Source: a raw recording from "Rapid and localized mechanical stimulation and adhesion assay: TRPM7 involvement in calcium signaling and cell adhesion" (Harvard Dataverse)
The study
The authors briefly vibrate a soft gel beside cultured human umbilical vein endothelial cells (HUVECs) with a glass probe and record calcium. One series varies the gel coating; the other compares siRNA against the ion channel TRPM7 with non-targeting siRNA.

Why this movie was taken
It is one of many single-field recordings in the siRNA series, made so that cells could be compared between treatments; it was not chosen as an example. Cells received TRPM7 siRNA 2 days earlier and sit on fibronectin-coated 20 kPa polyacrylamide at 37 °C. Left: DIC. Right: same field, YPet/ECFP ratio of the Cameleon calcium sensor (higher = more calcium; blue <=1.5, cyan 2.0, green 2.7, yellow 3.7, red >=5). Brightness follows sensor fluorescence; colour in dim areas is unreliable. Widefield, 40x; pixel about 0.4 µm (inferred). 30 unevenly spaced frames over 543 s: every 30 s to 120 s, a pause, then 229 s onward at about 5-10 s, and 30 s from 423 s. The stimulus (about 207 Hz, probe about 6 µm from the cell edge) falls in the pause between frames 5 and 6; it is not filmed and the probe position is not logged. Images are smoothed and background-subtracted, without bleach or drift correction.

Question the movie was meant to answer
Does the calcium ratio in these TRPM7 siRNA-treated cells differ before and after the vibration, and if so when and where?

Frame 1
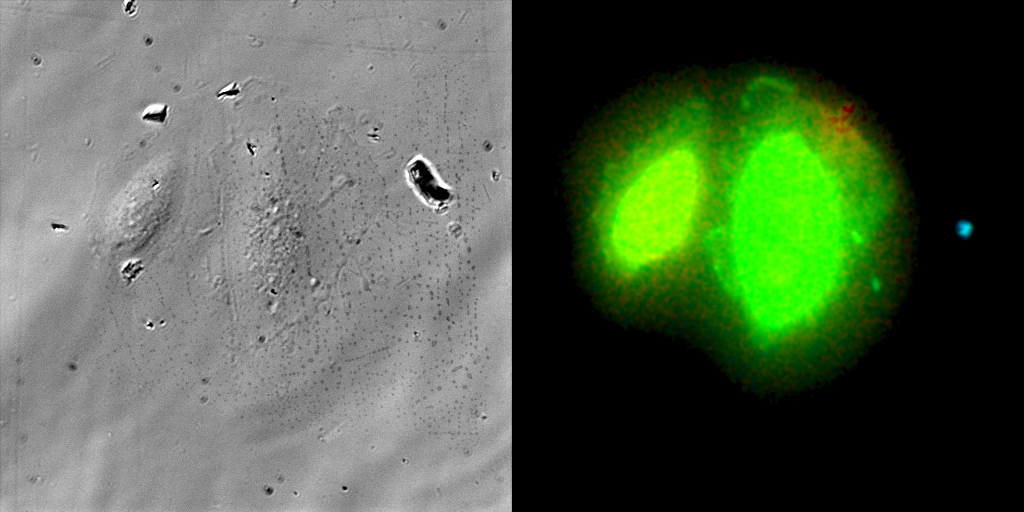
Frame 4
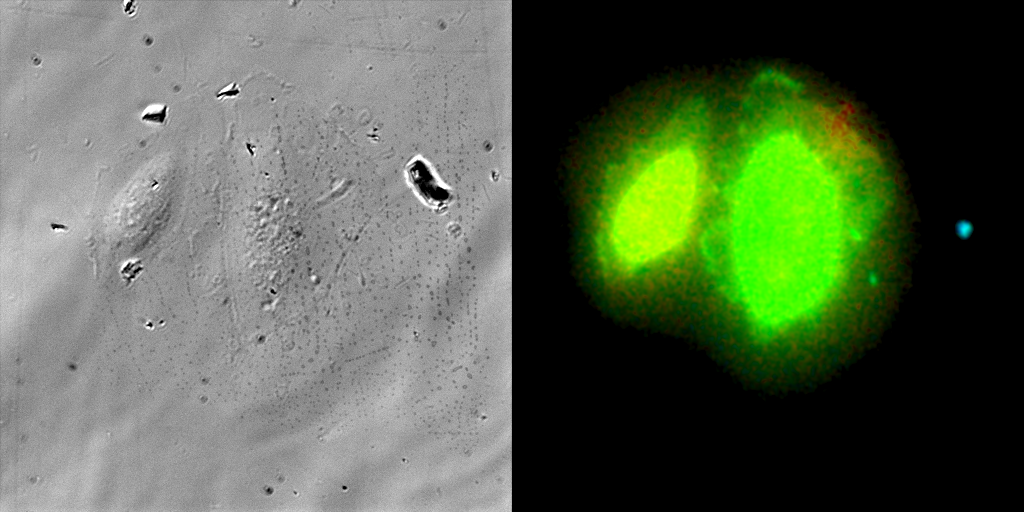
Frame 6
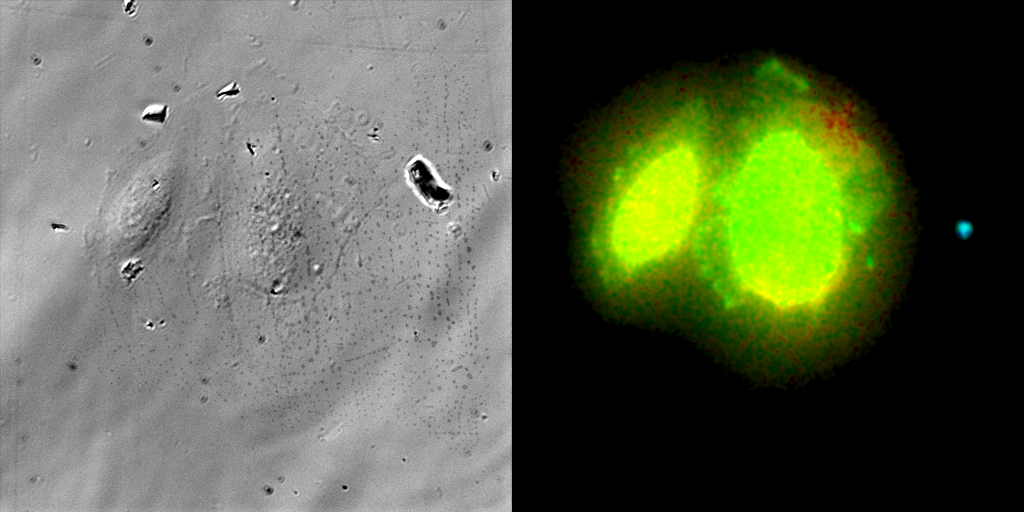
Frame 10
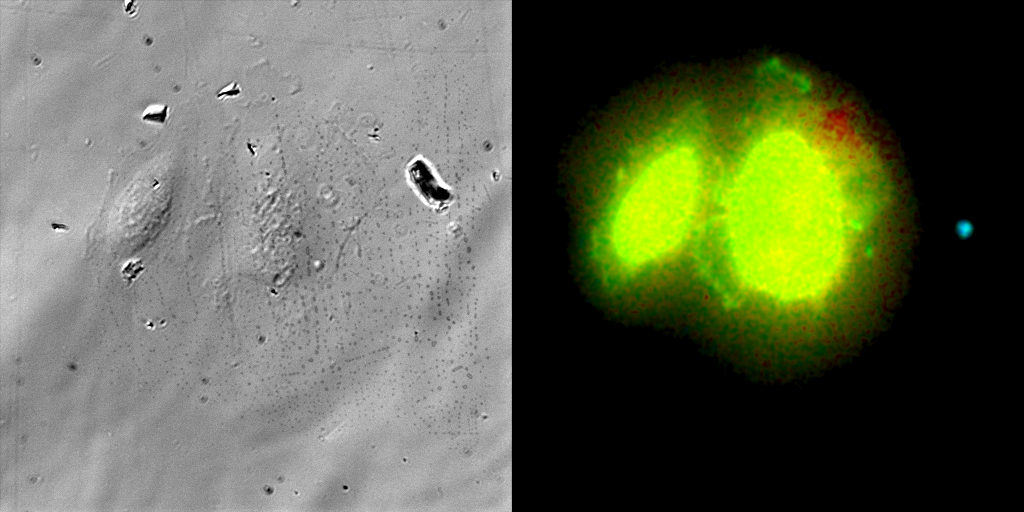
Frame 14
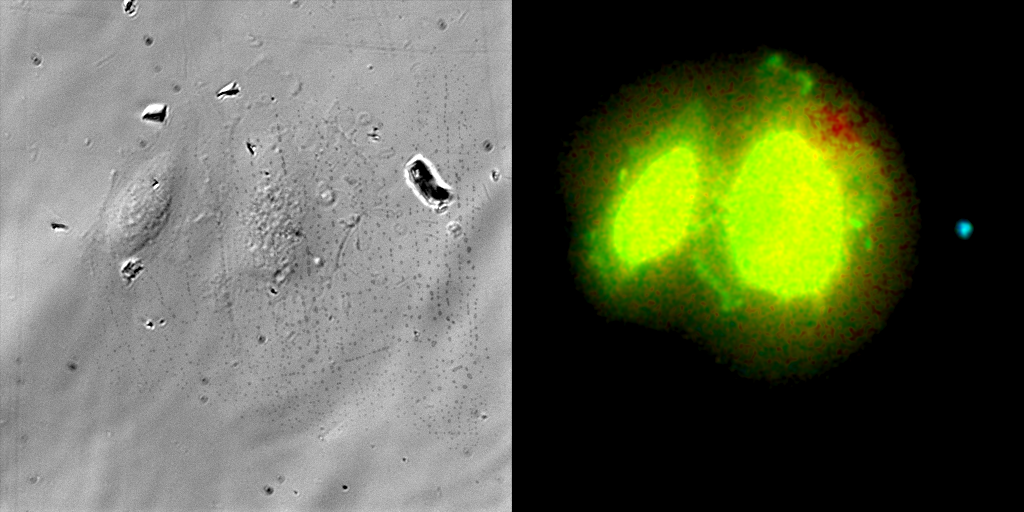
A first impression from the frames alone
A one-ended calcium rise spreads slowly through a TRPM7 siRNA cell, without a sharp wavefront. Seen: in the first frame after the vibration the lower border stands near 3.5 while the upper body is near 3.2. The border then eases as the lower third and then the upper body rise, and the body is nearly even by about 30-45 s on the schedule. Established: regenerative ER waves usually cross tens of micrometres in a few seconds, whereas buffered calcium spreads slowly and smoothly. Inference: a source at one end followed by diffusion, perhaps including diffusion of the mobile calcium-bound sensor, fits better than a regenerative ER wave. This suggests that entry survives TRPM7 siRNA while ER amplification is weak, but the peak may have passed in the unfilmed gap.

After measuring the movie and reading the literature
Calcium rises at one end, then spreads slowly
After the gel beside it was vibrated, this blood-vessel cell first showed extra calcium at one end, and the rise then crept through the cell over about 40-50 seconds; slow diffusion is a likely reason, but this movie alone cannot tell it from a slow, blurred front.

When filming resumed after the vibration, only the lower end of the larger cell, 1 of 2 in the field, had risen clearly. In a fixed mask excluding the moving rim, the lowest sixth stood at 3.34 and the rest at 3.23-3.25. Both cells had been drifting upward by about 0.001 per second; against that drift the lowest bands had gained 0.18-0.19 and most of the upper body 0.01-0.06. The rise then moved upward: 85% of the local plateau after 1.5 s at the lower end, 8 s at about 8 um and 48-55 s at the far end. The slope along the cell reversed from baseline, peaked at 234 s and was gone by 273-293 s. The smaller cell in the same frames showed neither step nor gradient, which argues against lamp, focus or processing. The observation is real.

How the rise travels is less certain. In this movie a broad front of 1-1.5 um/s fits better than diffusion in 3 of 5 treatments of the baseline, diffusion in 2 of 5, and arrival time follows distance at least as well as its square. Diffusion has support: one coefficient of 35-80 um2/s captures most of the change, and the same model driven from the wrong end at least doubles the error. The better evidence lies in two sister siRNA cells. C8 starts above a ratio of 4 at one end and equalises over about a minute, with D about 30; C6 gives about 25; in both the front fits far worse. In a third, C5, a front beats plain diffusion and a cell-wide source must be added. So diffusion is clear in 2 of 4 siRNA movies, possible in this one, and insufficient in another. The coefficients in C8 and C6 lie near a published 27 um2/s for calcium entering wounded MCF7 cells. A fast self-renewing wave during filming is unlikely, but the gap hides the onset.

A role for TRPM7 or weak ER release is untested. Of 2 non-targeting cells, one gave a brief local rise and one two global rises, on other days. The source paper already reports local responses and an 80% response under TRPM7 siRNA, measured in one circle near the probe. The same group showed earlier that these responses need external calcium and become mainly local when ER release is blocked. What is left as new is the timing of slow spread in a few cells, a modest addition. Matched control cells from the same dish-days, with calcium removed or the ER emptied, filmed through the stimulus, would decide it.

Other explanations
1. A slow broad front, or graded IP3-driven ER release added to diffusion: about 30%. For: front fits and linear arrival above; mean excess grows; C5 needs a uniform source term (BIC -554 against -431). Against: C8 and C6 prefer diffusion strongly and gain little or nothing from a source term.
2. A fast regenerative ER wave within the filmed period: about 3%. Against: 40-50 s for about 50 um; multicellular HUVEC waves average about 17 um/s. One in the unfilmed gap is not excluded, though the upper body had barely risen by f6.
3. Artefact of motion, focus, edge or drift: about 5%. For: retraction, clipped brightness, drift, no bleach or drift correction. Against: survives rim erosion and a fixed mask, spans about 50 um, absent in the neighbour.
4. Membrane wound rather than channel opening as the source (not exclusive with diffusion): open. For: prolonged source and retraction. Against: a related earlier device gave responses reduced by gadolinium and streptomycin; no leak test here.

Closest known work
Nearest: PMC3203865 (opened), same group, HUVECs, Cameleon, gel vibration. Sorts responses into global and local by thirds of the cell; EGTA abolishes most, thapsigargin or U73122 leaves mainly local ones. Differs: no TRPM7 siRNA; no spread kinetics or diffusion fit in the passages read. Left as new: only the timing of the spread in single cells.
PMC7895973 (opened): calcium entering a laser wound in MCF7 cells modelled as diffusion, D 27 um2/s; different cell and stimulus.
PMC3531288 (opened): mechanically started waves between HUVECs, about 17 um/s; multicellular.
PMC4337650 (opened): in mesenchymal stem cells TRPM7 is needed for ER release on laser-tweezer pulling without external calcium; different cell and stimulus.
PMC4422584 (opened): the source.

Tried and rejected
Edge artefact: rejected by erosion, fixed mask and angular sectors. Common drift or focus change: rejected by the neighbour and extrapolation. Projection, averaging or excerpting: one widefield plane, so thickness and out-of-focus light are summed but cannot make the gradient appear and reverse over time; 1.5 px smoothing is far below its 20-50 um scale; uneven frame times were used as logged; the unfilmed 120-229 s hides onset and peak.
Going against my reading: front beats diffusion in 3 of 5 baseline treatments; linear arrival beats quadratic; t50 is not monotonic (13 s at 56 um); in the raw fit a uniform rise was only slightly worse than diffusion (error 0.0354 against 0.0352), though it lost clearly after plateau normalisation (0.074 against 0.035); the fitted D varies from 35 to 80 with baseline choice; in C5 a front beats plain diffusion (-490 against -398) and wrong-end diffusion is nearly as good (0.136 against 0.123); non-targeting D1-C2 fits neither sensibly.
Failed runs: the first fit of other movies stopped on missing values, redone; a check returned nothing, redone in a check.

